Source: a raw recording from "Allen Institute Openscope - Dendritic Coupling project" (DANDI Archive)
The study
The authors image layer 2/3 or layer 5 pyramidal neurons in visual cortex of awake, head-fixed mice free to run on a wheel. They ask whether coupling between distal apical dendrites and cell bodies depends on how well visual input matches predictions.

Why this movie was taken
It is one of many recordings, collected to compare habitual sequences with later pattern violations; here natural movies play in their habitual forward direction. Female mouse 655580 (Rbp4-Cre;Camk2a-tTA;Ai93, 107 days), area PM, layer 5 neurons expressing GCaMP6f (brighter when calcium rises). Two planes were recorded simultaneously by two-photon at 9.5 Hz: left, nominal 13 µm, aimed at apical dendrites; right, nominal 353 µm, aimed at cell bodies. Bright cells can ghost between panels. Clip 0 to 50.12 s, 160 frames, each averaging 3 raw frames (about 0.3 s), which blurs fast events. Movies: 'Touch of Evil' 0.8-9.8 and 20.8-29.8 s, 'worms' 10.8-19.8 and 40.8-49.8 s, 'flower' 30.8-39.8 s, with 1 s blanks between. The mouse ran throughout (2.5 s means 6-63 cm/s). Motion-corrected and denoised by the authors; fixed contrast set separately per panel, gamma 0.7. Scale not recorded.

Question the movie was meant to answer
Which structures in each plane change brightness, when, and is there any relation between the planes, to the movies or to running?

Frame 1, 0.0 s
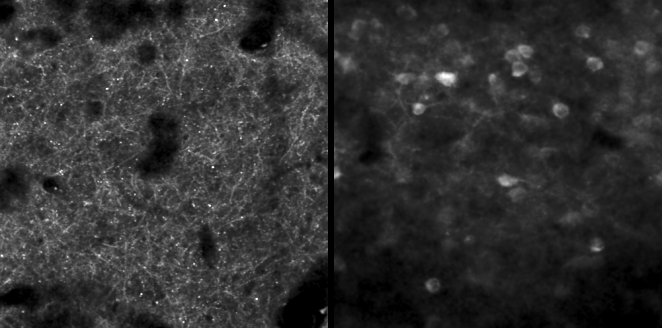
Layer 5 pyramidal neurons span the cortex in two compartments. The cell body collects input on basal and proximal dendrites and fires the output spikes, while a long apical trunk ends in a tuft in layer 1, where feedback from other areas arrives. In other work, back-propagating spikes meeting strong tuft input can trigger dendritic calcium spikes that drive bursts. The experiment asks whether that coupling depends on how well visual input fits expectation; here PM sees familiar forward movies, so this is a baseline while the mouse runs.

Near the pia, GCaMP6f fills a dense mesh of fine processes and bright puncta, probably tuft branches with some spines, crosscut dendrites or axonal boutons. Blood vessels, which carry no indicator, probably make most of the dark gaps. In the deeper plane, several somata appear as rings because GCaMP is largely kept out of the nucleus, and thin dendrites run among them. Few trunks can be followed, so no tuft branch can yet be assigned to a soma.

The screen is blank until 0.8 s. One soma outshines its neighbours and a few others are moderately bright, against many dim ones. The bright cell may have fired recently, but one frame cannot separate calcium from indicator expression or focal depth.

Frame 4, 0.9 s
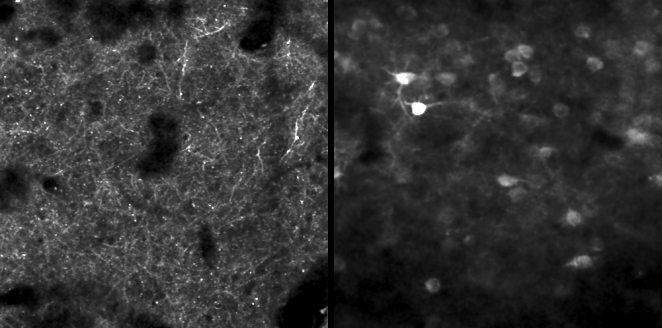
Individual layer 5 neurons are firing in separate brief episodes, while calcium also surges through restricted sets of tuft branches. The soma brightest at the start, and a ringed neighbour, dim within 0.9 s. This resolves the earlier doubt: much of their brightness was a decaying calcium transient.

Near the pia, a long branch and several scattered segments begin to brighten at 0.3 s, peak together at 0.6 s, then fade. Their shared timing suggests a single neuron's tuft, invaded by back-propagating spikes or a dendritic calcium spike. Their branched shapes argue against ghosts of somata. Two somata toward the right side peak at the same 0.6 s and fade with the branches, so either could own them; another soma that peaks at 0.3 s is already dimming by then and fits less well.

By 0.9 s, two neighbouring somata and their proximal dendrites fill strongly, probably during bursts, as different tuft branches light up. The lower of the pair was already rising at 0.6 s, before the film started at 0.8 s, and the upper one leaps up at 0.9 s, which leaves little time for visual drive. The tuft event itself arose under blank screen during slow running.

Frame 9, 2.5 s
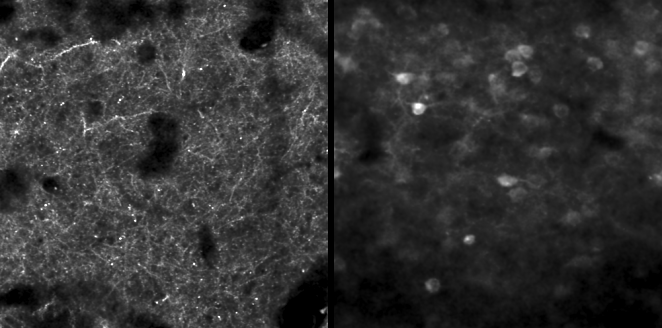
The two neighbouring layer 5 neurons finish their bursts and clear calcium on different schedules, so they were not driven in lockstep. The lower soma is already at its brightest at 0.9-1.3 s and fades from 1.6 s, whereas the upper one keeps rising to 1.3 s, when calcium also fills its proximal dendrites, probably because it went on spiking longer. Its dendrites dim before the soma, as expected if thin processes, with more membrane per volume, extrude calcium faster. Several other somata active at 0.9 s are also near baseline by 1.6 s.

The tuft branches lit at 0.9 s mostly fade by 1.6 s, and layer 1 stays fairly quiet until a short segment flashes at 2.2 s. At 2.5 s other long branches light together, probably one neuron's tuft or a few tufts. A small soma begins rising at 2.2 s and is brighter at 2.5 s, close in time but with no traced connection. These new events begin well into the film, so they are not simple onset responses.

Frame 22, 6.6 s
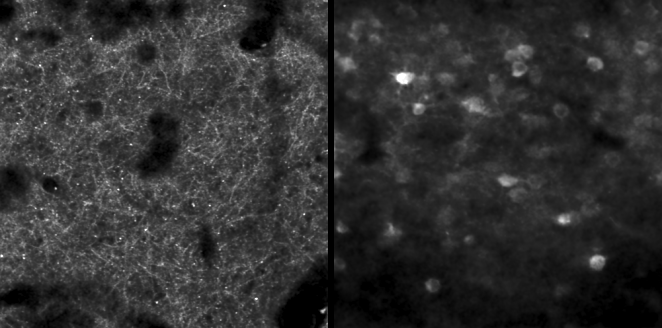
Layer 5 neurons take turns through the film, each with its own calcium episode. One soma in the cluster of ringed cells brightens through 3.2-3.8 s and then decays. A left-edge soma rises at 3.2 s, has dimmed by 3.8 s and is bright again by 5.0 s, so it probably fired two separate bursts. A second edge soma, lower in the field, is strongly active at 3.8-4.4 s. Other cells peak at 6.0 s, and by 6.6 s several scattered somata are active together. This turnover could reflect selectivity for changing film content, but one showing cannot separate that from running or spontaneous firing.

The tuft branches seen at 2.5 s peak at 2.8 s and have largely faded by 3.2 s, in step with a dim, blurred cell in the deeper plane. That cell, probably a soma out of focus, is a candidate owner of some of them. Different short segments light at 3.8-4.1 s, with the lower edge soma, and a forked one at 5.0-5.4 s. At 6.6 s no tuft branch stands out despite the active somata. Their tufts may be weakly invaded, or may lie outside this thin plane. The left-edge soma brightens without the same branches each time, so it gains no pairing.

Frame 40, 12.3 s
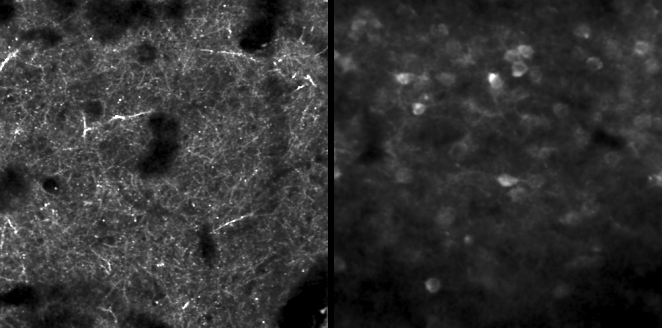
Layer 5 firing subsides before the film ends, then a widespread calcium event fills the tufts during the next film. The somata active at 6.6 s fade as three others near the field's edges brighten at 7.6 s, alongside a few short tuft segments. By 8.5 s both planes are quieter, so the 9.8 s blank did not cause the lull. The mouse was running more slowly then (about 9 cm/s, against 29 cm/s just before), so a contribution from movement cannot be excluded.

One soma begins rising at 10.4 s, before 'worms' starts, and peaks at 11.3 s with another. A third bursts at 11.7-12.0 s and is fading by 12.3 s. Long branches and short segments scattered across layer 1 start faintly at 12.0 s and are bright together at 12.3 s, about 1.5 s into the film, too late for a simple onset response. Among them are an angular branch and an edge branch already seen at 2.5-2.8 s, and the dim, blurred deep cell lights with them again, which makes it a repeated partner for those two. The rest may belong to other tufts. One soma turns bright at 12.3 s, mainly at one pole, perhaps its apical base or an overlapping cell. It is a candidate, though some branches were already rising before it.

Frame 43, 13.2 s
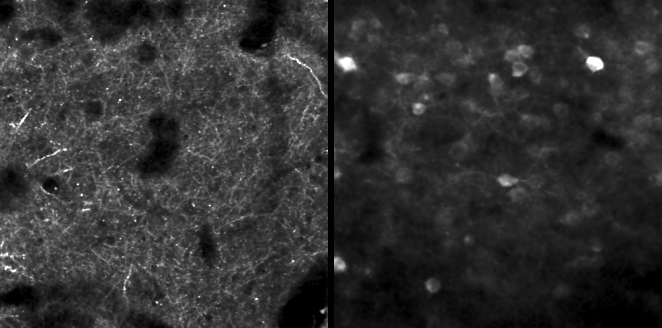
The widespread tuft event collapses while a different layer 5 neuron starts a strong burst. The layer 1 branches bright at 12.3 s are much dimmer at 12.6 s, whereas the bright-poled soma holds until 12.6 s and drops by 12.9 s. That order fits faster calcium clearance in thin processes, but does not establish that they belong to the same cell.

A ringed soma that was dim at 12.3 s brightens at 12.6 s and is saturated by 12.9 s, with a proximal dendrite filled; the fast, sustained rise suggests many spikes. A long tuft branch is faint at 12.9 s and bright at 13.2 s, when other segments and two edge somata also light up. Back-propagation takes milliseconds, so a 0.3 s lag behind the ringed cell would require continued bursting or a later dendritic spike. Two of the other segments are those that lit at 3.8-4.1 s, and the lower edge soma fires again with them, so that pairing now has two coincidences. One patchy tuft cluster overlies this soma's position, so ghosting is possible there. All this falls about 2 s into 'worms', not at its onset.

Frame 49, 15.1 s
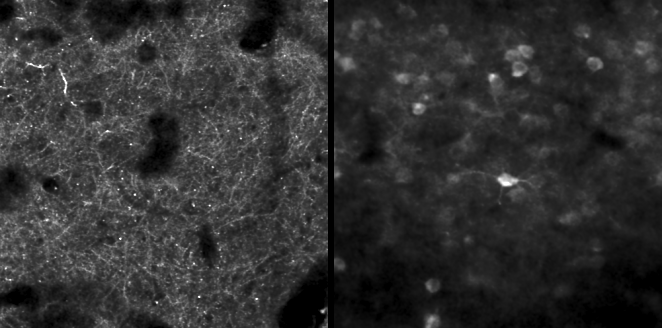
The layer 5 bursts end, leaving a lull of about a second, and then another neuron fires strongly. The saturated soma fades to a ring by 13.9 s as calcium clears and the GCaMP-poor nucleus shows again. The long tuft branch has almost gone by 13.6 s, while other segments last until then, so the branches do not share one time course. The patchy tuft cluster fades while the edge soma over the same position brightens at 13.6 s and stays bright at 13.9 s, which weakens the ghosting suspected earlier.

During the tuft lull, one small soma peaks alone at 14.5 s. At 15.1 s an elongated soma brightens and calcium fills at least three of its dendrites, probably through back-propagating spikes. A neighbour's bright pole also rises, and two long tuft segments light together. The shared timing makes them candidate partners, but a bottom-edge soma already active at 14.8 s is another possibility. This comes 4.3 s into 'worms', so is not an onset response.

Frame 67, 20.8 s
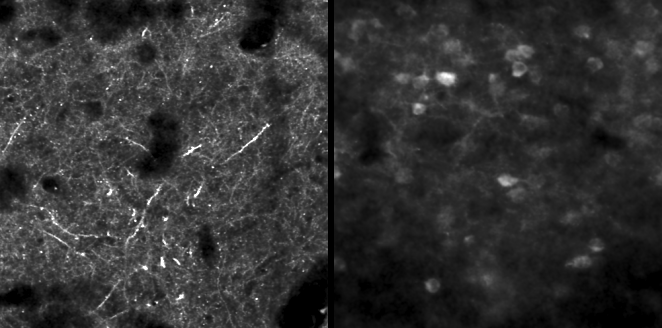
The elongated neuron's burst and the tuft branches that began with it at 15.1 s grow together, then the tuft clears first. At 15.4 s the soma saturates with its dendrites while the two long segments reach their peak and a forked one and several short ones join. They are still bright at 15.8 s and nearly gone by 16.1 s, whereas the soma decays over about 2 s. Its own thin dendrites follow the branches closely, so faster clearance from thin processes explains the mismatch and the pairing gains support. The bottom-edge soma peaked at 14.8 s and was already falling, so it fits poorly. The bright-poled soma rises with the branches and remains a rival; a ringed soma and another peak slightly later, at 15.8 s. Two lower somata that were active at 6.6 s fire together again at 16.4 s. A different set of branches lights at 18.6 s, late in 'worms', with a lower edge soma.

Both planes are quiet by 19.9 s, in the blank. One soma then rises from 20.2 s and is intensely active by 20.5 s, before the film returns. Many tuft branches follow, dark at 20.5 s and bright together at 20.8 s. The soma's start is therefore spontaneous or anticipatory, and the branches light too close to film onset for ordinary visual drive.

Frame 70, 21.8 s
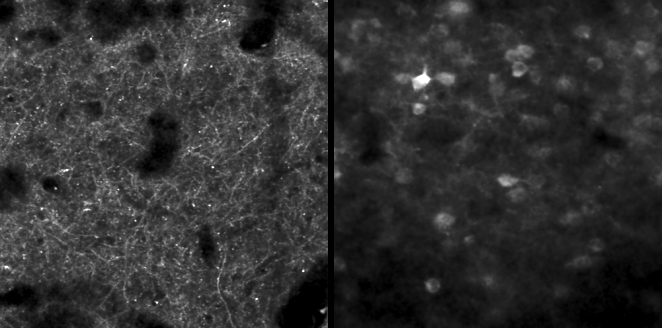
The layer 1 surge peaks and collapses, then a different layer 5 neuron bursts with no comparable tuft event. The branches brighten together until 21.1 s, fade sharply at 21.4 s and are almost gone by 21.8 s, as if they shared one brief drive. The soma proposed as their partner already dims at 21.1 s. Thin dendrites usually clear calcium faster than somata, so this order weakens the pairing, unless a dendritic spike outlasted somatic firing. A blurred patch low in the deeper plane follows the branches' time course more closely and may be an out-of-focus soma or trunk.

A star-shaped neuron beside the first soma, dim at 21.1 s, saturates by 21.4 s and fills a proximal dendrite. Only one thin tuft branch brightens clearly by 21.8 s, a weak match. Two other somata brighten at 21.1 s and stay bright. These responses follow film onset by 0.3-0.6 s, so visual drive is plausible, but one showing cannot establish it.

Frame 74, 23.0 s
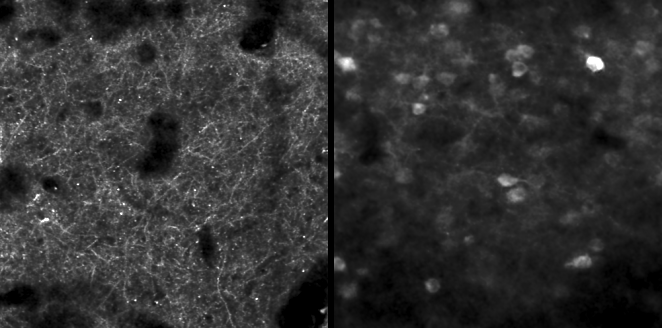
A single tuft branch now carries a strong calcium transient with little matching somatic firing. One long layer 1 dendrite, faint at 21.8 s, brightens along its visible length at 22.1 s, peaks at 22.4 s, is still bright at 22.7 s and is nearly back by 23.0 s. The star-shaped neuron is already losing calcium throughout, so it is a poor partner, and a top-edge soma active since 21.1 s peaks before the branch does. Only a small dim patch at the left edge of the deeper plane follows the branch, rising at 22.1 s, peaking at 22.4 s and fading after 22.7 s; it could be part of a cell at the border. A branch-restricted dendritic spike is possible, but in other work on V1 such events are rare and small (PMC6974354), so this may be the only branch in the plane of a tuft whose soma lies mostly elsewhere.

Somatic firing then passes to other cells. A left-edge soma is bright by 22.7 s, and a ringed neuron climbs to saturation at 23.0 s, its dark nuclear centre lost. The elongated cell's lower neighbour rises more gently. A compact tuft cluster lights only at 23.0 s, too late to identify which, if any, of these cells owns it.

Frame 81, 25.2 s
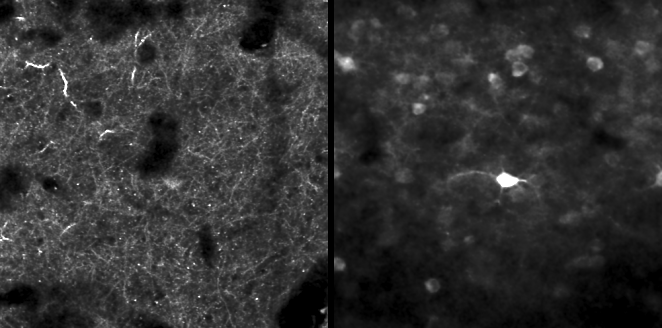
The elongated neuron bursts again with the same tuft branches as ten seconds earlier, after a different round of tuft activity has cleared. The compact tuft cluster stays bright to 23.3 s and fades by 23.6 s, alongside the ringed neuron and a lower soma, so timing still cannot say which owns it. A separate set of branches appears at 23.3 s and is nearly gone by 24.0 s; a left-edge soma brightens strongly at the same moment and is a candidate partner.

At 24.9 s two long tuft segments begin to light while the elongated neuron's soma and dendrite start to rise. By 25.2 s that neuron saturates with its dendrites, and the forked and short segments of 15.4 s are bright again in the same places. This repeat, in a different film, makes it the strongest soma-tuft pairing so far. It could reflect a dendritic calcium spike helping to drive a burst, or back-propagating spikes filling thin processes quickly. The bright-poled soma rises at both events and remains a rival, but it burst at 12.3 s without these branches and starts only at 25.2 s here. A left-edge and a right-edge soma are active too. A diffuse patch over the elongated soma's position in layer 1 is probably ghosting; the scattered branches are not. The film began 4 s earlier.

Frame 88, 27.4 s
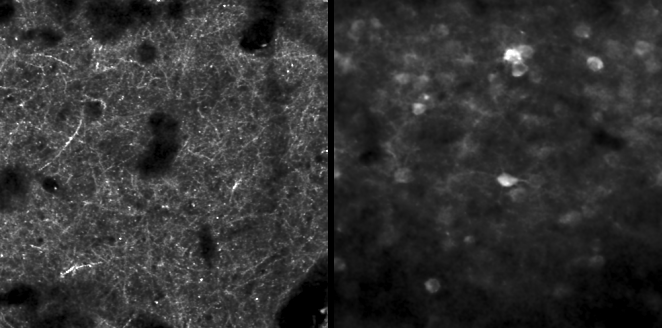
The repeated tuft event ends, and after a quiet spell another layer 5 neuron bursts as new branches light. The branches stay bright at 25.5 s and are nearly gone by 25.8 s, while the elongated soma remains saturated and then decays slowly. Its own dendrites dim with the branches, as they did at 16.1 s, so faster clearance in thin processes keeps it the best candidate owner. The left-edge soma fades with the branches too, but was silent at the earlier event. The diffuse patch in layer 1 follows the elongated soma, supporting ghosting.

The bright-poled soma peaks at 25.5 s, and a ringed soma and another at 25.8 s, the same three that followed the elongated cell at 15.4-15.8 s. A small group therefore fires in a similar order in two different films, perhaps through shared input. At 26.5 s a forked tuft segment and a lower-right soma are bright together, and the segment is nearly gone by 26.8 s. That soma and a lower-left one also fired together at 6.6 and 16.4 s, each time 5.6-5.8 s into a film. By 27.4 s a cluster cell, quiet at 27.1 s, is very bright, alongside several scattered branches. These could be its tuft, but this is a single coincidence, 6.6 s into the film.

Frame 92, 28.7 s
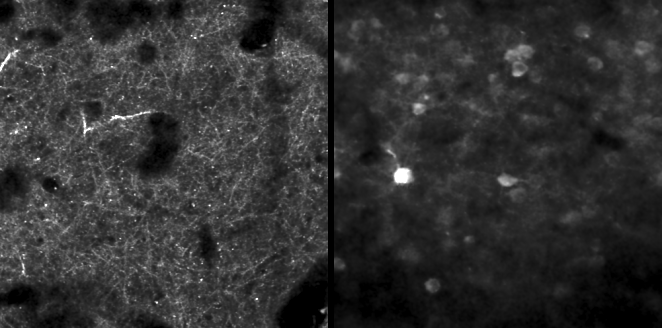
One layer 5 neuron ends a burst with a matching tuft event, and another builds up gradually as a familiar set of branches lights. The cluster cell stays bright to 27.7 s and drops by 28.1 s. Most of the branches proposed as its tuft do the same, which strengthens that pairing. One segment is already fading at 27.7 s, though, and a beaded branch lights only then, so more than one tuft may be involved.

The next neuron, dim at 27.4 s, brightens in steps from 27.7 s along with its proximal dendrite, and saturates by 28.7 s. Layer 1 is quieter at 28.1 s; then an angular branch and an edge branch light at 28.4 s and brighten further by 28.7 s, as the soma climbs most steeply. The timing suggests a pair, but these are the branches that lit at 2.5-2.8 and 12.3 s, when this soma was at baseline. The dim, blurred deep cell that accompanied them both times lights again now. It is the more consistent owner, and the saturating neuron probably only coincides, or shares input with it. No trunk is traced. This comes about 7 s into the film, and the earlier events fell elsewhere in theirs, so no fixed film time explains the branches.

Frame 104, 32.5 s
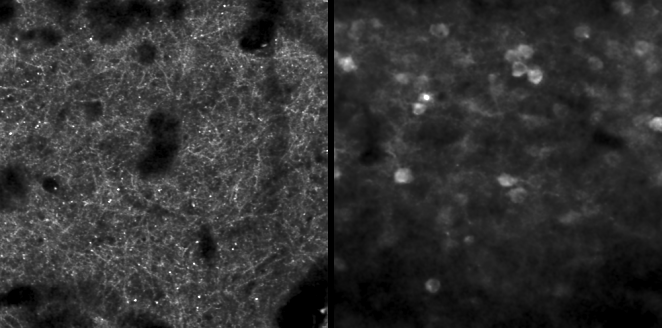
One layer 5 neuron keeps firing through the end of the film, the blank and the start of 'flower', yet layer 1 responds only briefly. Its soma dips until 29.6 s, refills along with its proximal dendrite by 29.9 s, stays bright to 31.8 s and falls by 32.5 s. Such a plateau needs repeated spiking, and because it spans the blank, no single film scene can be sustaining it.

The angular branch is gone by 29.3 s and does not relight during about 2 s of renewed somatic activity, which argues further against its belonging to this neuron. Different short segments flash at 29.6-29.9 s, and a blurred deep patch, probably an out-of-focus cell, peaks at 30.2-30.6 s.

A compact spot, perhaps a crosscut apical trunk, brightens at 29.3-29.6 s and again at 32.1 s. A right-edge soma peaks at the same two moments, so the two may belong to one cell or share input. By 32.5 s a cluster cell and a left-edge soma are active as well. No tuft branch stands out then, 1.7 s into 'flower'.

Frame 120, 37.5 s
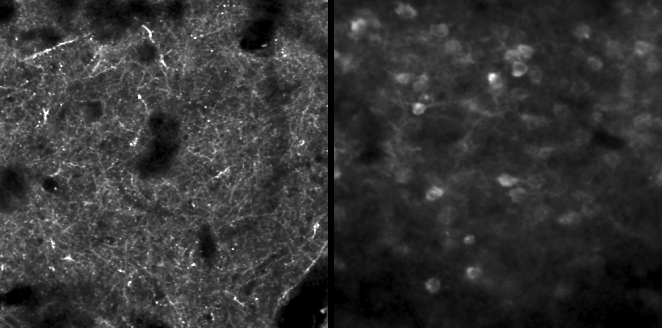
Layer 5 firing passes from cell to cell with almost no tuft calcium, and then layer 1 fills abruptly. By 33.4 s the elongated neuron's lower neighbour is bright while the cluster cell has dimmed; the cluster cell is bright again at 34.0 s, so it probably fired two bursts. After a lull at 35.0 s, when one short tuft segment lights alone, a soma near the top edge saturates at 35.9 s with two others and a short deep dendrite. Layer 1 hardly changes, so in this plane strong somatic firing has no visible tuft counterpart.

All have dimmed by 36.6 s. Scattered branches start faintly at 37.2 s and are bright together at 37.5 s. Two moderately active somata start with them at 37.2 s and also jump at 37.5 s, so they are the best-timed candidates. The bright-poled cell lights at 37.5 s as well, but the branches are not those that accompanied it at 12.3 or 15.4 s, so this event gives it no consistent tuft. All this comes 6.7 s into 'flower', so it is not an onset response.

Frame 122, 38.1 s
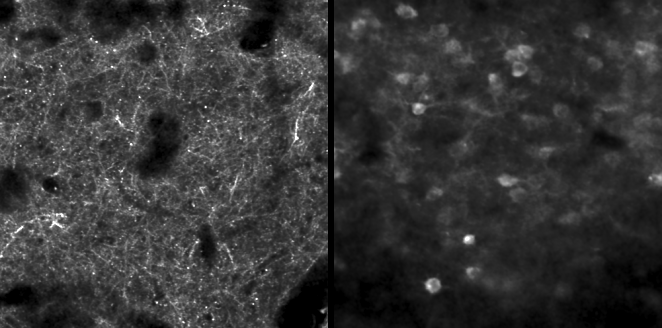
Calcium passes from one set of tuft branches to another within 0.6 s, so layer 1 is being recruited by different dendrites in turn rather than by one shared surge. The branches bright at 37.5 s dim by 37.8 s and are nearly gone at 38.1 s, when a long branch, a branched cluster and other segments light elsewhere. Beside one vessel, a segment brightens next to a fading branch, which argues against a diffuse rise across the neuropil or a simple common effect of running.

The bright-poled soma holds through 37.8 s and then drops. The two somata that began with the first branches are already fading at 37.8 s, as the branches are, so they remain the better match.

As the new branches appear, two lower somata and one at the right edge brighten sharply, probably in bursts. Any could own some of them, but their simultaneous onset leaves this unresolved. A top-edge soma peaks alone between the two events. All this falls about 7 s into 'flower'.

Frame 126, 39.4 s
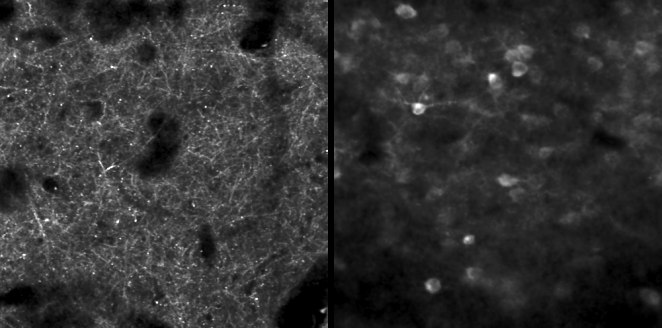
Layer 1 calcium moves on through further sets of tuft branches, and its timing now separates some candidate partners from 38.1 s. The long branch dims by 38.5 s, as do the small lower soma and the right-edge soma. The branched cluster near the edge holds to 38.5 s, when the bottom ringed soma saturates, then fades before that soma does. This makes the ringed cell a plausible owner of the cluster, though its later peak would also fit continued spiking after a shared event.

Another soma flashes at 38.5-38.8 s. Different branches beside a vessel light at 38.8-39.1 s and are gone by 39.4 s, with no clear somatic partner.

Firing then passes to a top-edge soma and a bright-poled cell at 39.1 s. At 39.4 s a neuron fills its proximal dendrite as a short forked tuft segment and a longer one light. That pairing is a single coincidence, 8.6 s into 'flower' and before the blank.

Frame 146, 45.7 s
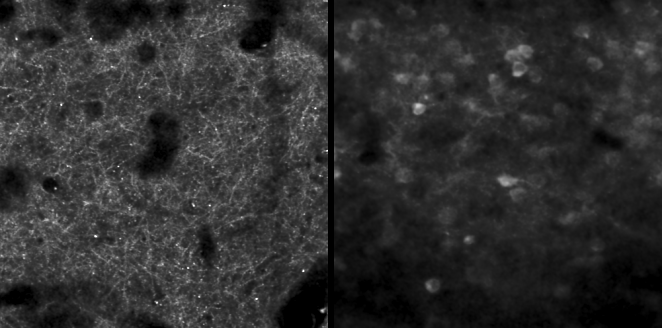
The layer 5 neuron filling its dendrite at 39.4 s builds within 0.3 s to a saturating burst, and layer 1 fills at the same moment. By 39.7 s, just before 'flower' ends, its soma and several proximal dendrites are brightest, while the forked tuft segment lengthens, the longer one brightens and further branches light. They remain at 40.0 s and are mostly gone by 40.3 s, in the blank, while the soma stays saturated. The shared onset supports the pairing, and the early loss fits faster clearance in thin processes. However, a blurred corner soma rises over the same interval, and this neuron's burst at 0.9 s lacked these branches.

After 'worms' returns, the bright-poled soma fires in separate bursts at 41.6, 42.9 and 44.7 s, and the cluster's lower cell at 41.6 s. Short tuft segments flash at 41.6-42.2 s, but none of these bursts has a broad tuft event. Another soma flares at 43.2-43.5 s.

The elongated neuron, which burst 4.3 s into the first 'worms', stays at baseline through 45.7 s, and so do the branches paired with it, so that burst was not reliably evoked by the film. By 45.7 s both planes are nearly silent although the mouse is still running.

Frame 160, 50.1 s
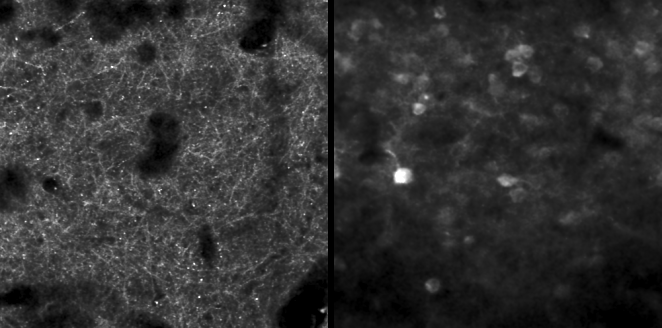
One layer 5 neuron bursts twice, and the angular and edge branches light once between the two peaks rather than with both. Its soma, rising from 47.9 s, saturates with its proximal dendrite at 48.5 s, when the branches are still dark. They jump at 48.8 s, as the soma is already dimming, stay bright at 49.2 s and are gone by 49.5 s. The soma, only partly recovered, saturates again at 50.1 s with no branch response.

These are the branches of 2.8, 12.3 and 28.7 s, and the dim, blurred deep cell is bright with them again at 48.8-49.2 s. It has now accompanied all four events, whereas the saturating neuron was at baseline in two. The blurred cell is therefore the likelier owner; the saturating one may share input with it. The bright-poled soma also rises modestly, but was dark at 28.7 s. No trunk is traced. The saturating neuron's bursts straddle the film's end, so 'worms' alone cannot explain both.

Earlier, a small star-shaped soma fires at 46.3 s and a lower-right one at 46.6-46.9 s without a tuft response. The same two fired together at 6.6, 16.4 and 26.5 s, also 5.5-6.1 s into a film. At 47.6-48.2 s other branches and bright puncta light and mostly fade by 48.5 s; a cluster cell peaking at 47.6 s is one candidate partner.

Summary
Layer 5 pyramidal neurons fire from deep somata, while their tufts in layer 1 receive feedback. GCaMP6f reports calcium in each compartment: probably spiking in somata, and back-propagated spikes or dendritic calcium spikes in tufts. Throughout the movie, individual neurons burst for about 0.3 s to a few seconds, and firing passed between cells, with lulls near 8.5, 14.5, 19.9 and 45.7 s. Saturating bursts often filled proximal dendrites (15.4, 25.2, 39.7, 48.5 s).

Layer 1 activity was usually briefer. Separate sets of branches lit together at 0.6, 12.3, 15.4, 20.8, 25.2, 27.7, 37.5, 38.1 and 39.7 s, mostly fading within about a second. One set lit with the elongated neuron's burst at 15.4 s and again at 25.2 s. Another lit four times (2.8, 12.3, 28.7, 48.8 s) with a dim, blurred deep cell. Some somata burst with little tuft calcium (35.9, 50.1 s), and one branch lit with little somatic firing (22.4 s). Faster clearance from thin processes, as reported in V1 (PMC6974354), probably explains much of the mismatch in duration.

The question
Partly answered. In the deep plane, somata and some proximal dendrites change; in the superficial plane, tuft segments and puncta do. Between planes, the best evidence is repetition: the elongated neuron and its branches at 15.4 and 25.2 s, rising together and silent together in the second 'worms', and the blurred cell with the four-times branches. The neuron saturating at 28.7, 48.5 and 50.1 s is not a consistent partner of those branches. Bursts without tuft events suggest incomplete coupling, but tufts may lie outside the plane, and no trunk is traced.

Neither plane as a whole repeated its activity when the same film returned, and some events began in blanks (0.3, 20.2 s) or spanned them (28.7-31.8 s). Two somata did recur at a similar time in several films (below). Continuous running did not sustain firing, and activity showed no clear relation to speed in 2.5 s means, though 20 values are few. Violations cannot be tested.

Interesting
1. Two lower somata fire together at 6.6, 16.4, 26.5 and 46.3-46.9 s, always 5.5-6.1 s into 'Touch of Evil' or 'worms' but not in 'flower', and at no other time. Two films share the timing, so learned trial timing is as plausible as content. Confidence is low to moderate: four events, picked from about 40 cells. Many repeats with varied film lengths and shuffled order would test it.

2. The angular and edge branches have one consistent deep partner, a blurred cell probably out of focus, although far brighter somata coincide with single events. Confidence is moderate. It warns that a bright neighbour can look like the owner; a volume stack tracing the trunk would test it.

3. One branch lights alone at 22.1-22.7 s, matched only by a dim patch at the deep plane's edge. It could be a local dendritic spike, which is rare in V1 tufts (PMC6974354), or part of a tuft whose soma is mostly out of view. Confidence is low. Sparse labelling with fast imaging of soma, trunk and tuft, plus NMDA-receptor block, would test it.

